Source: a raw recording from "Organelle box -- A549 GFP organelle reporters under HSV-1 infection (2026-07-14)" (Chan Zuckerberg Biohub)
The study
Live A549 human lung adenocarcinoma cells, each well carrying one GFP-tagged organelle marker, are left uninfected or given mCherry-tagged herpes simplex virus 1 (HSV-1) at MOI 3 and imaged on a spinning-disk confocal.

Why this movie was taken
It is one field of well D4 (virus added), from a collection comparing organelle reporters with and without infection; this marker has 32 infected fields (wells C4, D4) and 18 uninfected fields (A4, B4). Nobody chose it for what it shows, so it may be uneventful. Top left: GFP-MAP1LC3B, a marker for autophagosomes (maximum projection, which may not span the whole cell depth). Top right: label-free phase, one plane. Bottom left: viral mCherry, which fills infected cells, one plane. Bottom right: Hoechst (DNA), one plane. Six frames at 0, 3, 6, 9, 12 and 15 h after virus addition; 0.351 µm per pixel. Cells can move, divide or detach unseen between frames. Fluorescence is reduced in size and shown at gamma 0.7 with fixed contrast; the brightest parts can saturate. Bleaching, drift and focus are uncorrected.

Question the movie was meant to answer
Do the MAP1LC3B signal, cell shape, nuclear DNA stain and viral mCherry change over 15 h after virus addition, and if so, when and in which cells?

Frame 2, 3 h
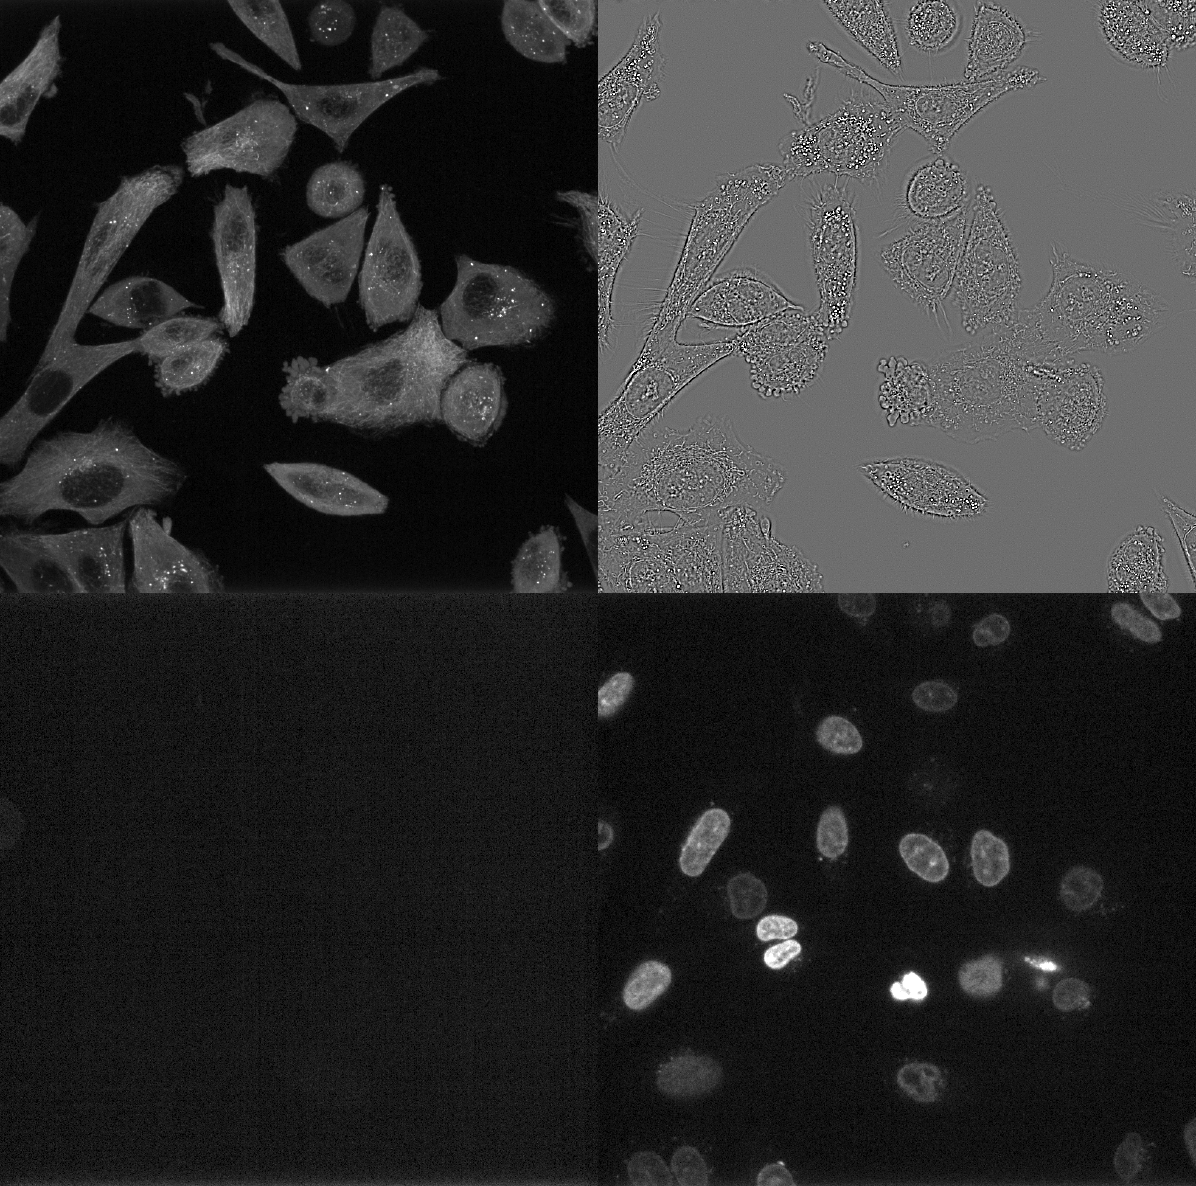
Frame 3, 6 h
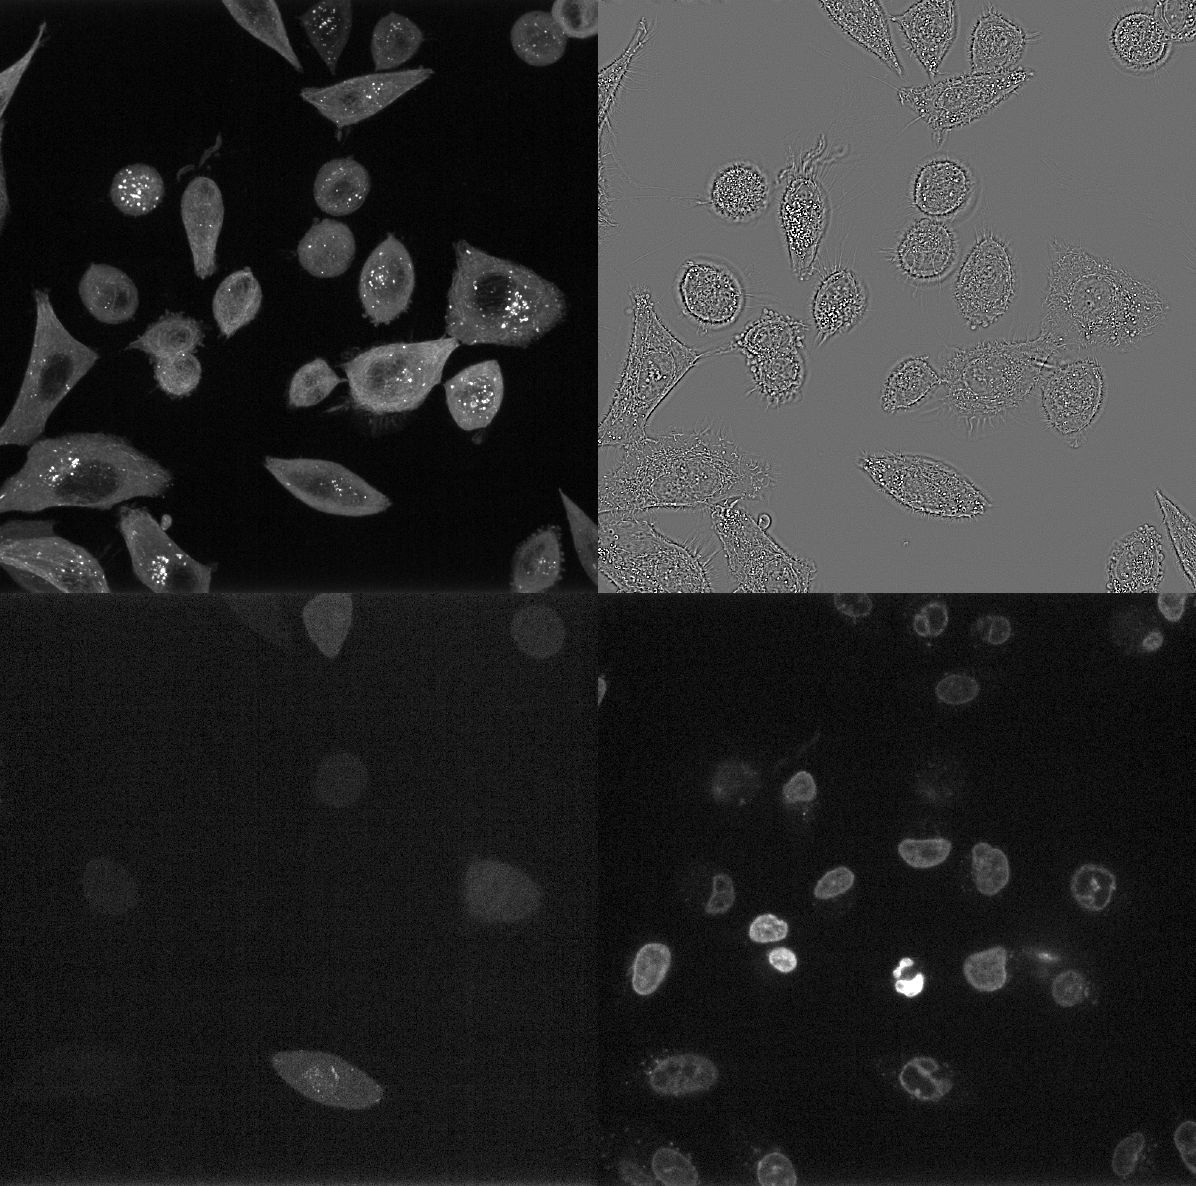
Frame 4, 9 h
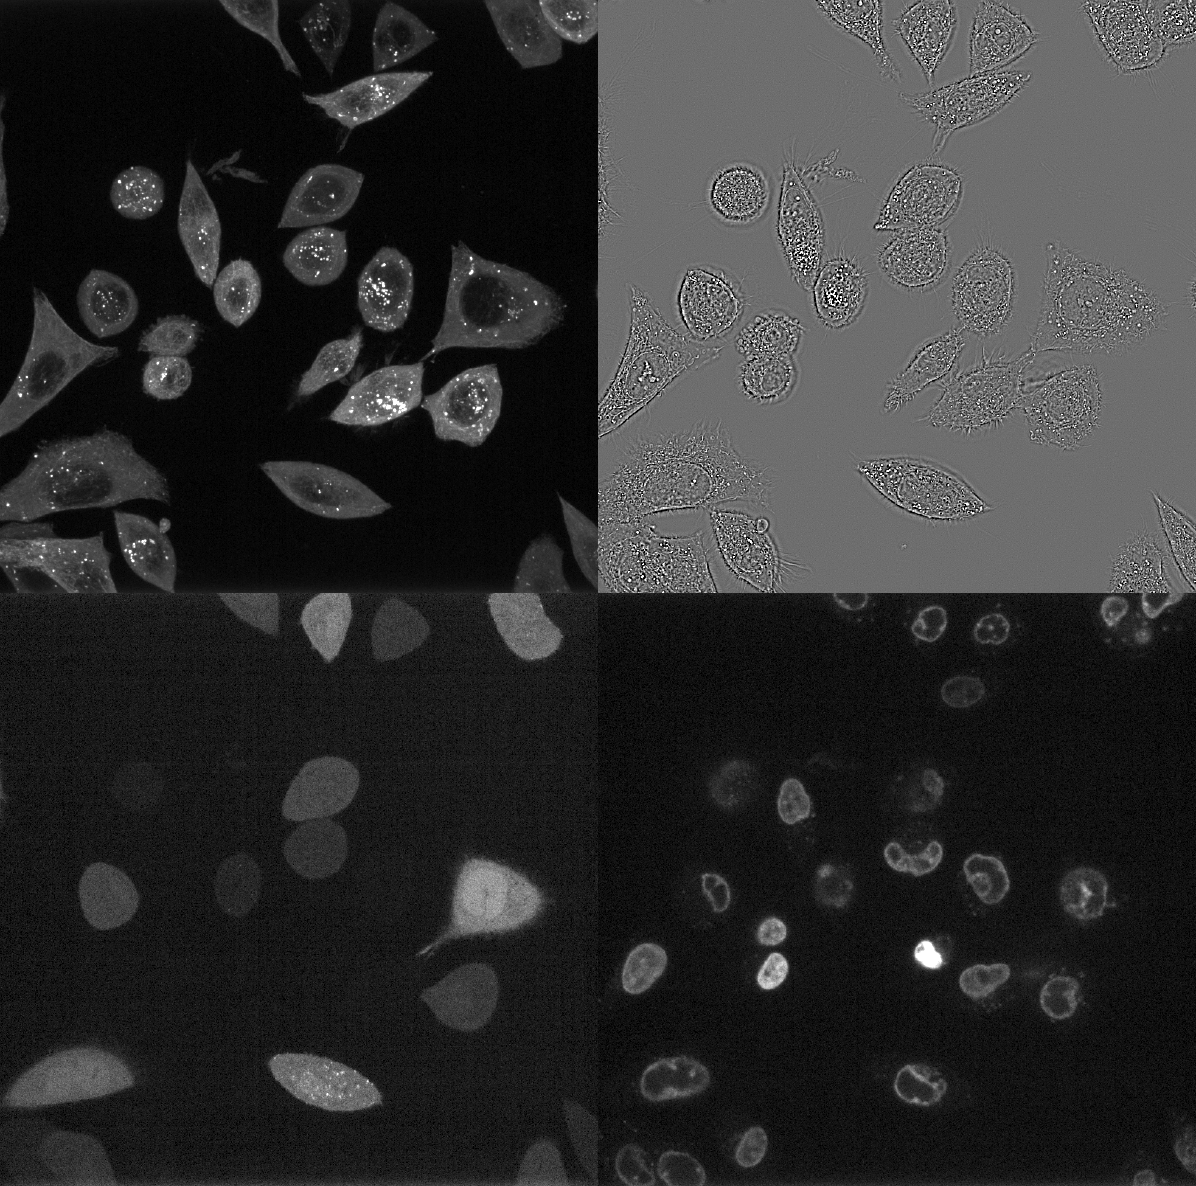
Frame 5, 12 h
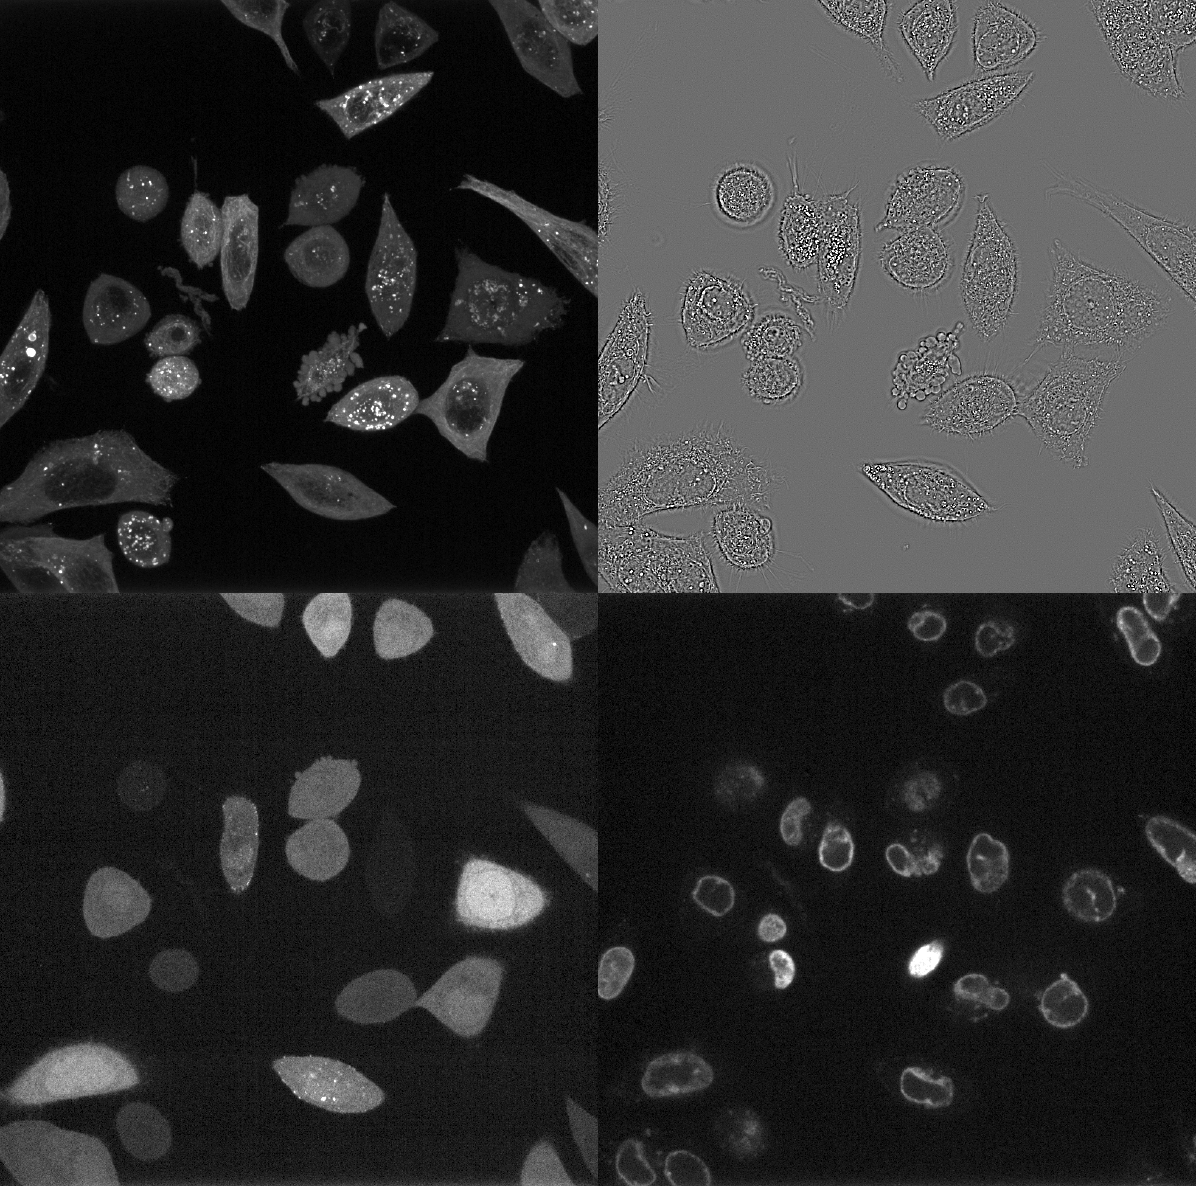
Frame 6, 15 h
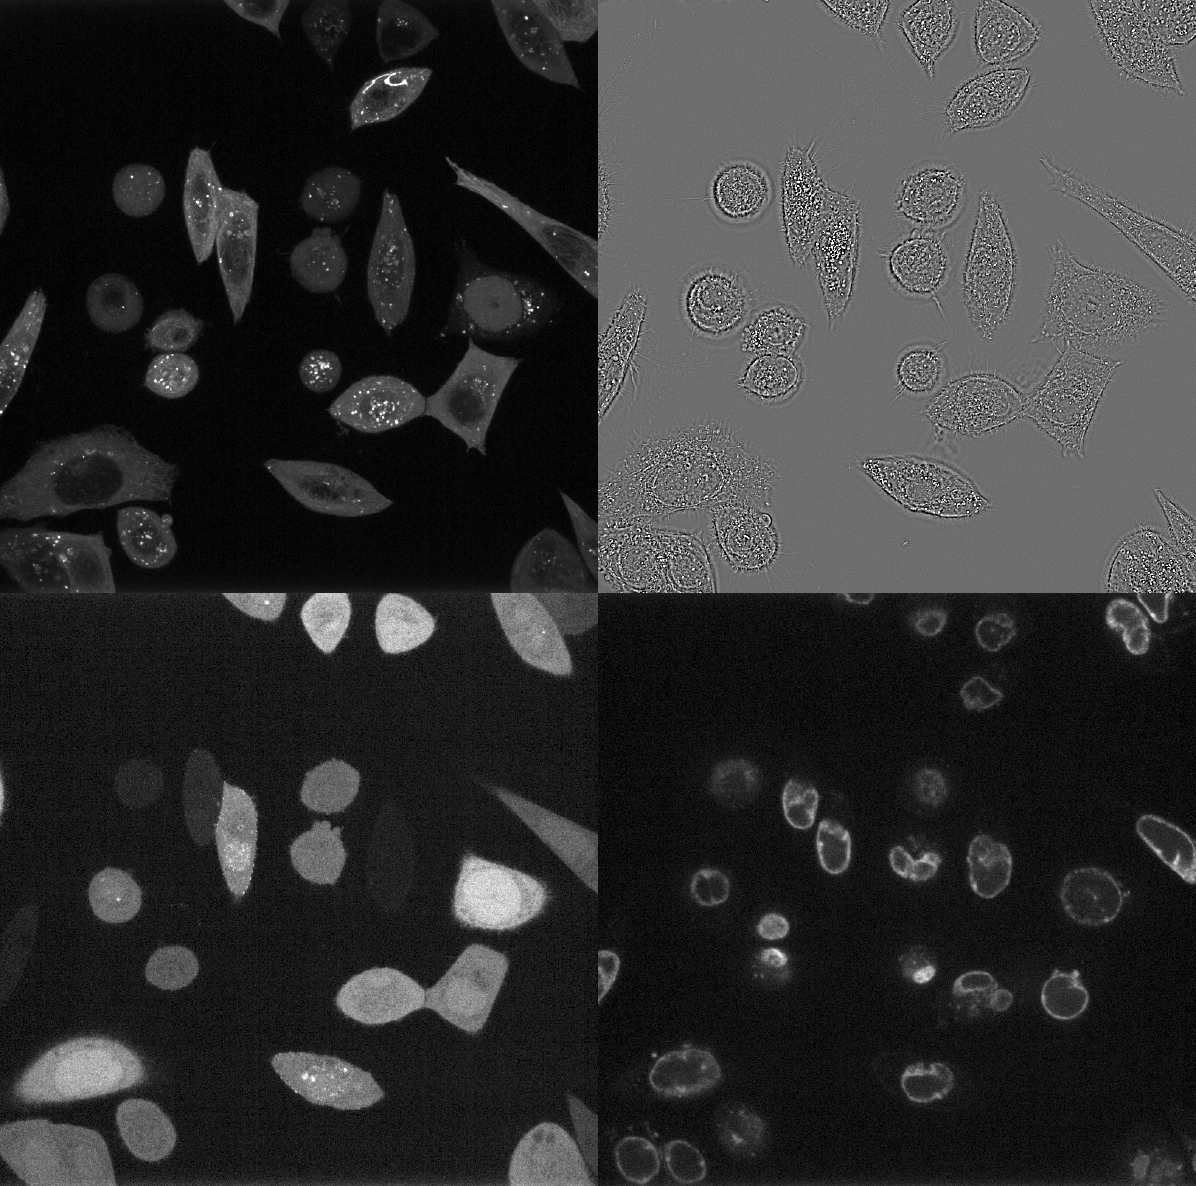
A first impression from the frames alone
LC3B reverses from cytoplasmic to nuclear in one strongly expressing cell, with puncta left around the nucleus. Seen: perinuclear LC3B puncta thin out by 9 h. At 12 h nuclear and cytoplasmic LC3B are about equal. At 15 h the nucleus is clearly LC3B-bright over a dim cytoplasm, while chromatin is confined to the rim of a widened nucleus. The lower-left cell has comparable mCherry but an LC3B-dark nucleus, so reporter level and bleed-through are poor explanations. Established: LC3 can shuttle through the nucleus, and some uninfected cells are nuclear-enriched. Inference: nuclear trapping (for example in or around replication compartments), selective cytoplasmic loss, or changed nuclear pore or envelope permeability could each produce this. The difference between two equally mCherry-bright cells suggests a discrete late state rather than a graded effect of viral load.

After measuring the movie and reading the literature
Autophagy marker turns nuclear late in some infected cells
In 6 cells across 3 of 4 herpes-infected movies, the diffuse signal of an autophagy marker (GFP-LC3B) switched from brighter outside the nucleus, or equal, to brighter inside it within 3 to 6 hours; this was seen in none of 2 uninfected movies, and in only 2 or 3 of the 6 cells did the nucleus itself clearly gain signal.

LC3B in these A549 cells has a diffuse, partly fibrous cytoplasmic pool that leaves the nucleus dark, plus bright puncta. In the right-hand spread cell of D_4_7 the diffuse pool reverses. The nucleus is dark to 9 h, near-equal at 12 h, and at 15 h evenly bright out to the Hoechst rim of an enlarged nucleus, over an almost empty cytoplasm with puncta outside. N/C goes 0.21, 1.2, 5.4. Restricting cytoplasm to pixels carrying >60% of nuclear mCherry lowers the last value to 3.9, against 1.5 for mCherry. The nucleus gains about 3-fold, and summed GFP falls 45%, so there is both gain and loss.

Z-stacks, free GFP and a non-viral death control were not available, so identity of the signal, cause and mechanism are untested. Artefacts explain the main cell poorly: cytoplasmic mCherry persists where GFP vanishes, arguing against bleed-through and rupture, and the cell stays spread. The lower-left cell, about 25% dimmer in mCherry, keeps N/C 0.44.

The reversal occurs in 6 cells in 3 of 4 infected movies, two wells: one each in D_4_7 and D_4_13 (0.41 to 1.77), and four in C_4_7 (0.95 to 3.6, 0.67 to 3.1, 0.72 to 2.2, 0.57 to 2.3). C_4_4 shows none by eye. The rough denominator is 87 mCherry-positive nuclei. Clear nuclear gain is limited to 2 of the 6, with a third moderate; in the other three cytoplasmic loss dominates, and two of those rounded, where projection or stack clipping could contribute.

Two uninfected movies gave no switch in 283 tracked pairs, but the tracker finds only about half of known cases, and 6/87 against 0/70 is weak. Uninfected nuclear-enriched cells reach 1.9, overlapping some end values; the clearest lineage was so from 0 h. The distinguishing feature is the change, not the end level. Switching cells span mCherry 0.10-0.71, so reporter level does not set it.

Equalisation through leaky pores, known late in HSV-1 infection, does not alone put the nucleus above the cytoplasm; retention or later cytoplasmic depletion is needed. Loss of a microtubule anchor (ICP0) is a speculation.

The record has no paper. The nearest paper, PMC12294389, shows nuclear LC3B antibody staining in HSV-1 cells is non-specific and saw no nuclear GFP-LC3B puncta. Steady EGFP-LC3 nuclear enrichment is known. What is left as new is the abrupt, late, diffuse single-cell reversal. The archive's 3D GFP stacks and other GFP markers would test it.

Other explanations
1. mCherry bleed-through. Against: in the main cell at 15 h, cytoplasm with >60% of nuclear mCherry has a quarter of nuclear GFP; mCherry-bright cells stay LC3-dark; switching cell D has low mCherry, 0.096. ~2%.
2. Projection, rounding or stack depth. Main and D_4_13 stay spread and the bright zone follows the Hoechst rim, so unlikely there (~5%). C_4_7 C and D rounded; stack clipping could have removed cytoplasm, so weaker (~25%). GFP is a projection while mCherry is one plane, so the matched ratio is approximate. Bleaching cannot raise a nucleus.
3. Leaky envelope or dilated pores. For: HSV-1 dilates pores by 16 h in Vero cells (PMC6584977), and the main cell is near-equal at 12 h. Against as sole cause: equalisation does not give N/C 2-4 unless the cytoplasm is then depleted while the nucleus is sealed; that sequence is not excluded for A, C and D. Leak plus nuclear binding ~30%.
4. Cytoplasmic loss only. Excluded in main and D_4_13 by nuclear gain; dominant or sufficient in A, C and D. 
5. Plasma-membrane rupture. Against: cytoplasmic mCherry is kept and the main cell stays spread. ~3%.
6. Free or cleaved GFP. EGFP alone equalises, so plain equilibration does not give 3.9; a retained fragment is possible. ~20-25%.
7. Ordinary variability. Uninfected nuclear-enriched cells reach 1.6-1.93 in the cell-masked ring and 2.49 in the cruder ring. Final values of D_4_13 (1.77), C and D overlap that range; what differs is the change over 3 h, not the end value. ~10%.
8. Generic late stress or death. No non-viral control. ~35%.

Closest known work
Nearest: PMC12294389 (opened in passages): in HSV-1-infected HOG cells and OPCs, polyclonal LC3B antibodies stain replication compartments, but staining persists in LC3B knockouts, LC3B is absent from nuclear fractions (6 h, m.o.i. 40), and no nuclear GFP-LC3B puncta were seen. Same: nuclear LC3B in HSV-1 infection. Differs: here a GFP reporter, diffuse not punctate, live, 12-18 h, a minority of cells; antibody artefact cannot apply. Its abstract's statement that GFP-LC3 shows no nuclear staining goes against generalising this finding.
PMC2843706 (opened): steady EGFP-LC3 nuclear enrichment ~1.8-fold, insensitive to leptomycin B. Same: nuclear reporter pool. Differs: uninfected, no abrupt switch reported.
PMC13622259 (opened in passages): stretch- or leptomycin-induced nuclear LC3 via clathrin heavy chain. Same: stimulus-driven nuclear LC3. Differs: no infection in the passages read.
PMC6584977 (opened in passages): late HSV-1 pore dilation; no LC3 in the passages read.
PMC2882321 (opened in passages): ICP0 dismantles microtubules; only a possible upstream step.
PMC4403807 (not opened): autophagy in HSV-1 infection.
Left as new: the timed, single-cell reversal of diffuse GFP-LC3B late in infection.

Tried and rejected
First automated N/C over all nuclei gave many false values above 5 because rings around rounded cells fell off the cell; replaced by mCherry-restricted rings. That stricter screen missed the main cell, so its counts are not a prevalence. Tracking flagged 17 infected transitions; only 3 were accepted, the other 14 (mostly very low mCherry) were not counted and not each reviewed. In the last frames the looser count of N/C>1.5 gave 1, 1, 3 and 6 nuclei in main, D_4_13, C_4_4 and C_4_7; those in C_4_4 and the extras in C_4_7 were not reviewed.
Against the reading: nuclear gain is small or absent in A, C and D; cell C's nucleus falls 0.087 to 0.073 from 15 to 18 h; the main cell loses 45% of summed GFP; no matched value for main at 12 h or C at 18 h; uninfected nuclear-enriched cells exist; C_4_4 shows no clear case.
A threshold in viral reporter level is not supported: switching cells span nuclear mCherry 0.10-0.71. Loss of fibrous texture was judged by eye only. A check was a failed script, later fixed.

